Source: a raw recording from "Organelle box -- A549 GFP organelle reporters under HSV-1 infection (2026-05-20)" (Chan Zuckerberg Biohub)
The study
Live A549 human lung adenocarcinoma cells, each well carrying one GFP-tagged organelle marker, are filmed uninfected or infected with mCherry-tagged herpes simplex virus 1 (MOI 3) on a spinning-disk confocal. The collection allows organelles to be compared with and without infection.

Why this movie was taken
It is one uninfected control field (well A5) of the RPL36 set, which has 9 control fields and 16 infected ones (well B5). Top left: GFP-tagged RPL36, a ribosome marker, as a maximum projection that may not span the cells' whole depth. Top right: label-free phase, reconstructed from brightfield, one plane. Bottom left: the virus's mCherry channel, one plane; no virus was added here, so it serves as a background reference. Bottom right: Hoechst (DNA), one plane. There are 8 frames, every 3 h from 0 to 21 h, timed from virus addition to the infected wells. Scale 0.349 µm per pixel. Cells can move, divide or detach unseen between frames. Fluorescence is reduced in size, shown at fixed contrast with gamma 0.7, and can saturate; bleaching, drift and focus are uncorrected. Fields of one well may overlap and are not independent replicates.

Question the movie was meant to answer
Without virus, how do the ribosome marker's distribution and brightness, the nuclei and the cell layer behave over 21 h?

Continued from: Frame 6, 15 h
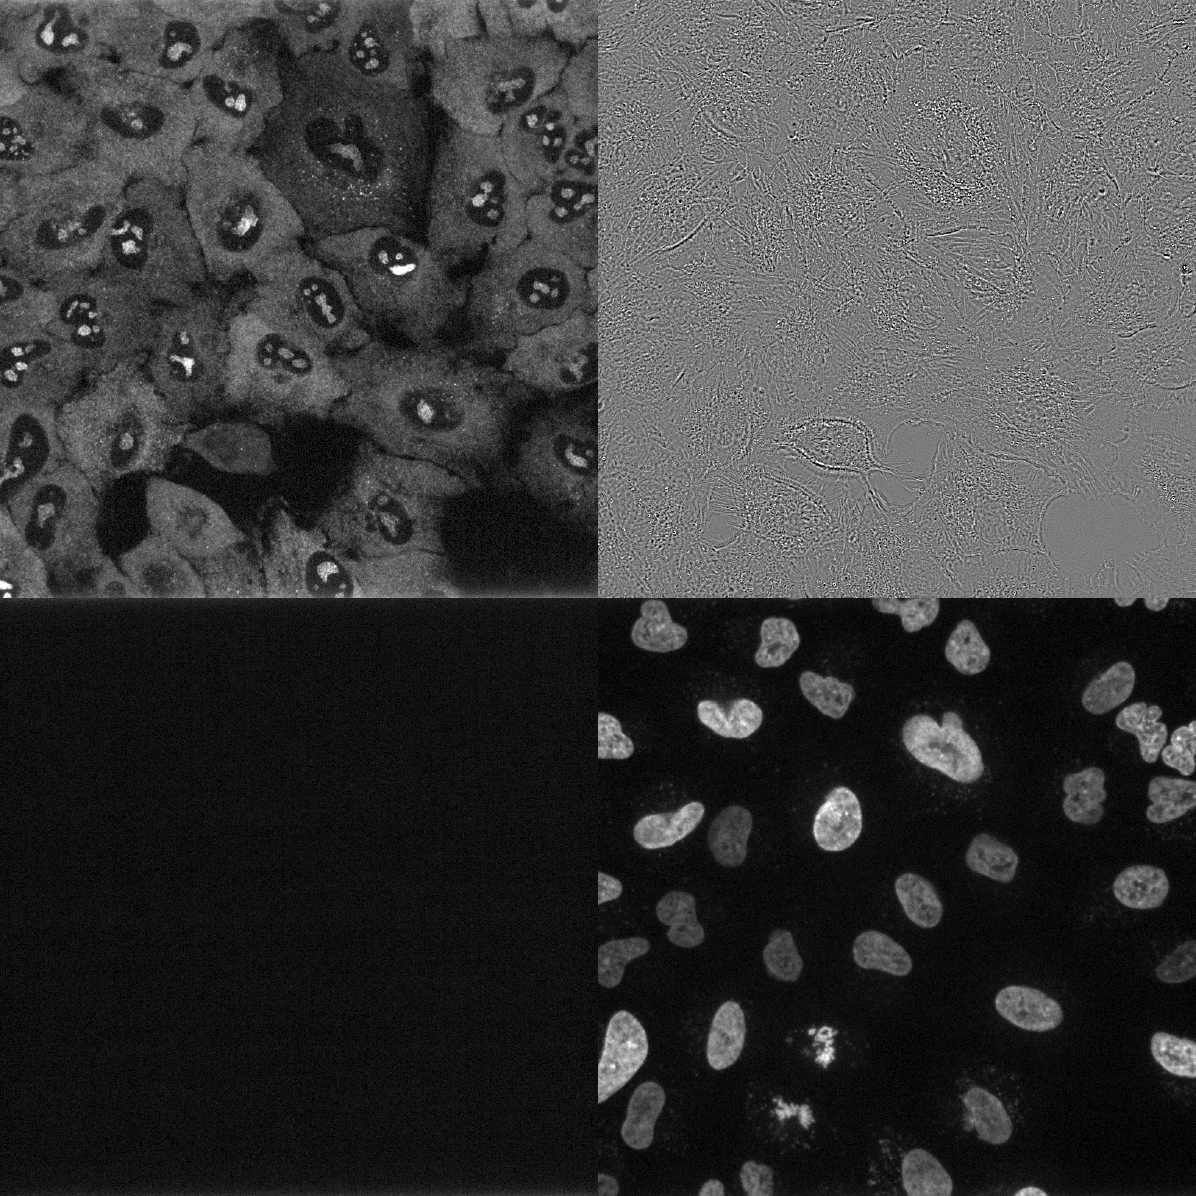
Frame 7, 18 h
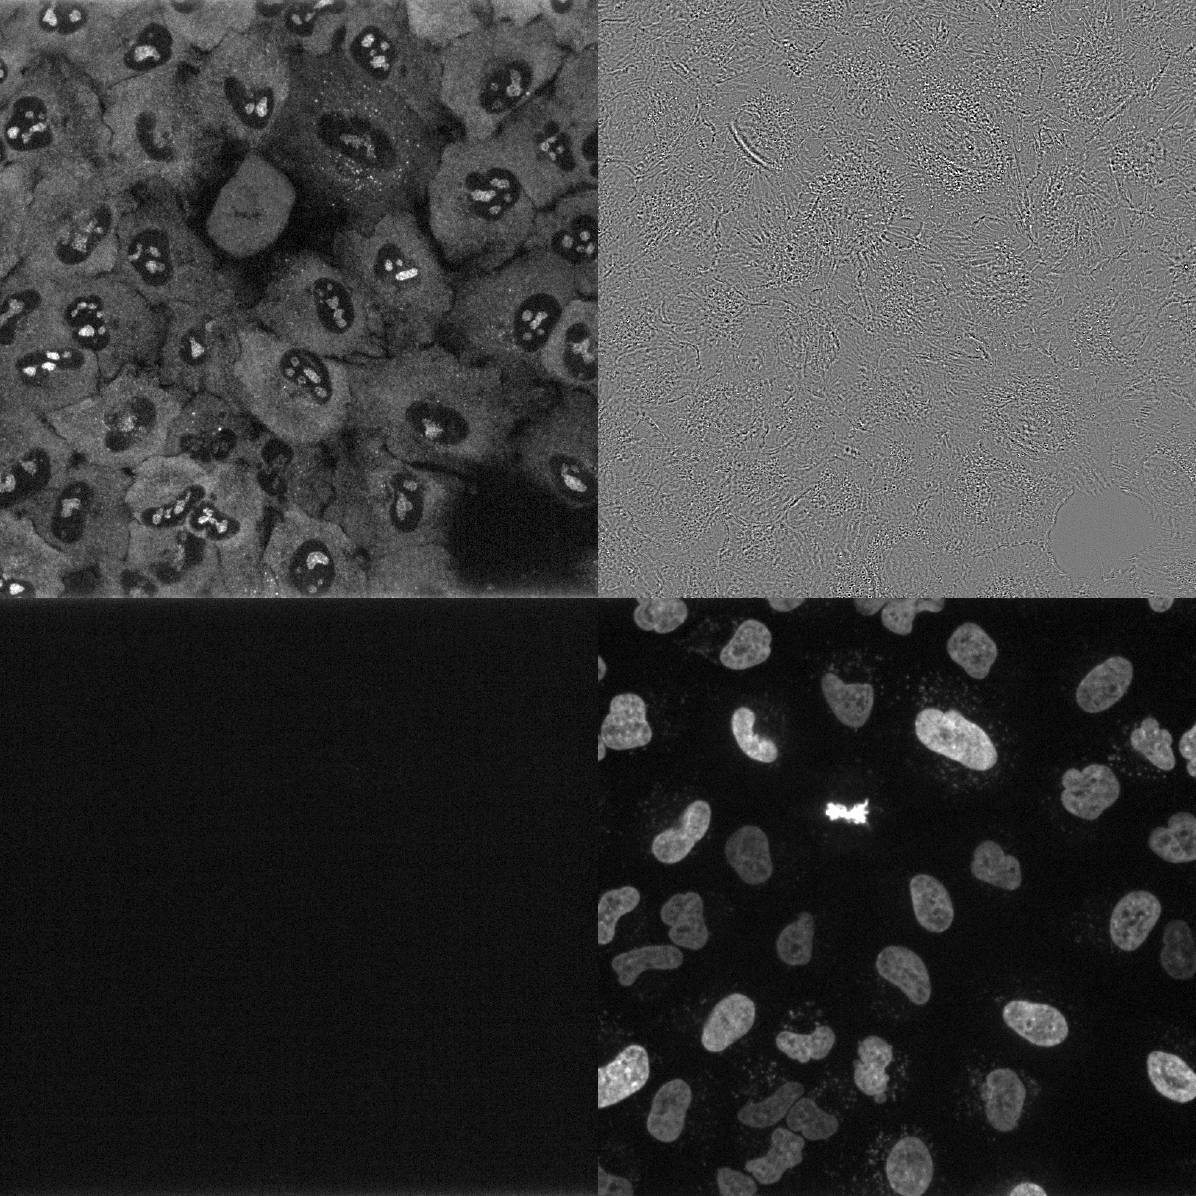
A new mitosis has reached metaphase. The central-left cell, whose large Hoechst-bright nucleus at 15 h fits duplicated DNA, now holds a compact chromosome plate and has rounded up, leaving bare ground alongside. Its nucleolus has dispersed; RPL36 fills the cell except for a thin line at the plate, as expected if ribosomes mix freely but are kept out of packed chromatin.

Both 15 h mitotic cells have divided: four interphase nuclei now lie where the two ragged chromatin masses were. The upper pair is Hoechst-brighter, lobed and without bright nucleoli, like the fragmented nucleus; the lower pair is Hoechst-dim with bright nucleoli, like the nucleus pressed against it. Each pair thus probably descends from one of those cells, and the upper pair's weak nucleoli may continue its mother's state and not just slow recovery from mitosis. Its cytoplasm is also less RPL36-rich, but by a smaller factor than its nucleoli. Respreading has closed the ground around them, leaving one main gap at lower right, about as large as before.

Cytoplasmic Hoechst puncta are more evident around several nuclei, perhaps dye in lysosomes or mitochondrial DNA; they arise without virus. mCherry stays at background.

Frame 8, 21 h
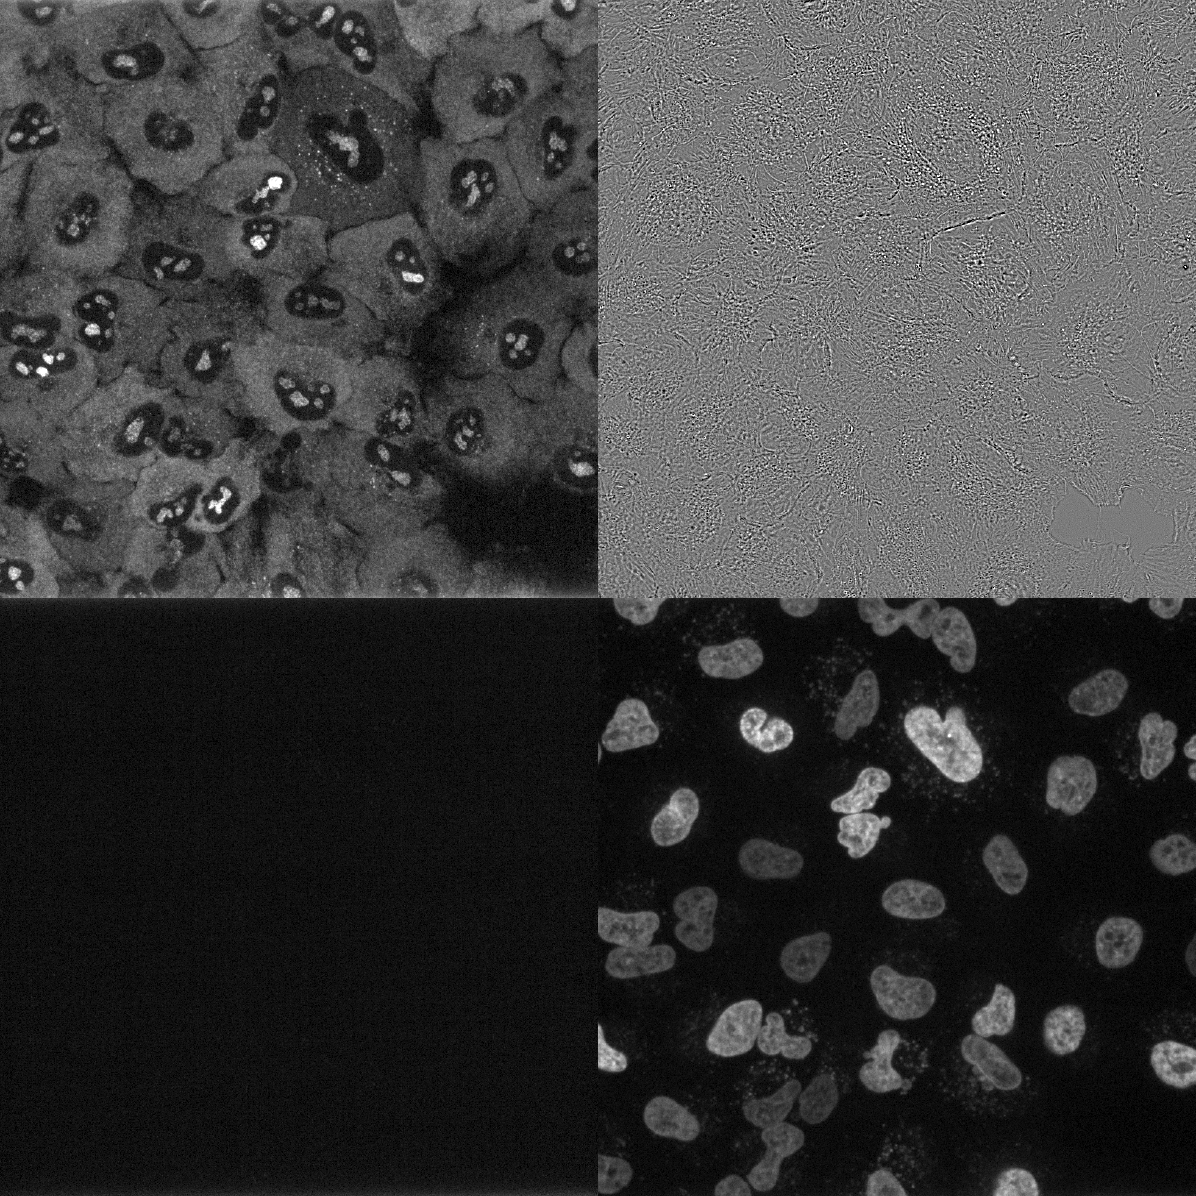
The metaphase cell has completed division: two separate RPL36-filled daughters, each with a lobed nucleus and bright nucleoli, now lie on opposite sides of the former plate. Ribosome assembly has therefore probably restarted within three hours, as after the earlier divisions. One daughter's nucleus carries a small chromatin bud, perhaps from a lagging chromosome or uneven envelope reassembly. Both have respread over the ground bared by rounding. At lower right, two smaller nuclei replace one large, Hoechst-bright nucleus, probably an unseen division.

The upper lobed pair from the 15 h mitoses stays irregular, with nucleolar RPL36 no brighter than its cytoplasm, while the lower pair's nucleoli are two to three times brighter than theirs. The lack is therefore persisting beyond the time in which other daughters recover. The large-nucleus cell, ribosome-poor in its cytoplasm, again shows the deep nuclear notch it has carried since 0 h, which was shallower at 18 h, probably through rotation or focal plane.

Cells have narrowed the last gap slightly, while RPL36 looks dark over a wider area beside it, probably because thin lamellae hold few ribosomes. Over 21 h, most uninfected cells retain nucleolar and cytoplasmic RPL36 except transiently in mitosis, and lobed nuclei and Hoechst puncta occur without virus. mCherry stays at background.

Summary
RPL36 follows the ribosome cycle: import into nuclei, assembly in nucleoli, then export to the cytoplasm. Most interphase cells held this pattern throughout, with bright nucleoli, ribosome-poor nucleoplasm and filled cytoplasm; the cell with the fragmented nucleus, and later its probable daughters, lacked bright nucleoli.

Mitosis interrupted it. RPL36 spread through condensed-chromosome cells at 12 and 15 h and around the metaphase plate at 18 h, and was weaker over packed chromosomes. In the newly divided pair at 3 h it was mostly diffuse, with small foci gathering at the chromatin. In the next frame, three hours later, nuclei at those sites had nucleoli again, so ribosome assembly had probably restarted, except that one pair after the 15 h mitoses kept weak ones. Nucleolar number and nuclear lobing also changed outside visible mitosis, showing that interphase nuclei are mobile and deformable.

Division and migration, including entry from outside the field, raised the number of nuclei from roughly 25 to 45. Bare ground fell from about 27% to 3% of the field, despite brief reopening by mitotic rounding, leaving one main gap at lower right by 21 h.

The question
The movie answers it clearly in kind but only partly in quantity. Without virus, RPL36 keeps its nucleolar and cytoplasmic distribution (0, 6 and 21 h), except for reversible mitotic dispersal (3, 12, 15 and 18 h). Cytoplasmic brightness is steady, within about 6% of its starting value, but the typical nucleolar peak is about a fifth lower at 15 to 21 h than before. A second field of this well also declined, by about a third. Crowding, younger daughter nuclei, bleaching or focus could each contribute. Typical nuclear Hoechst brightness halves while cytoplasmic puncta increase, so dimmer nuclei alone would not show infection. One infected field compared here lost more nucleolar signal, about 60%, while its cells retracted and mCherry rose. In this control, nuclei divide and are often lobed, the layer approaches confluence without evident mass death, and mCherry stays at background in every frame. Fields of one well are not independent and frames are 3 h apart, so rates and well-to-well variation remain open.

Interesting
1. A fragmented nucleus may survive mitosis. It persisted to 12 h beside a Hoechst-dim neighbour; both sites held condensed chromosomes at 15 h and four nuclei at 18 h. Hoechst brightness and nucleolar state link the lobed upper pair to the fragmented nucleus and the lower pair to the neighbour. This could mean inherited segregation errors. Confidence is moderate, because division was not seen directly. Test: film histone and lamin markers every few minutes, with and without Hoechst illumination.

2. Weak nucleoli may be inherited. The fragmented nucleus lacked bright nucleoli before mitosis, and its probable daughters still had nucleolar RPL36 no brighter than cytoplasm at 21 h, whereas the adjacent pair's was about two to three times its cytoplasm. Slow recovery alone does not explain this; rDNA loss, stress or low import could. Confidence is moderate for the difference, low for cause. Test: follow the lineage, and measure nascent rRNA with 5-ethynyluridine, rDNA copies and p53.

3. The large, Hoechst-bright, notched-nucleus cell showed no division over 21 h. Its nuclear profile exceeded 500 µm², against roughly 200 to 400 µm² for most others, and perinuclear cytoplasmic RPL36 was about 55 to 70% of that in other cells throughout. It may be polyploid or arrested, or merely flat or a weak expresser. Confidence is high for appearance, low for meaning. Test: measure DNA content, cell volume, p21 and endogenous ribosomal protein.

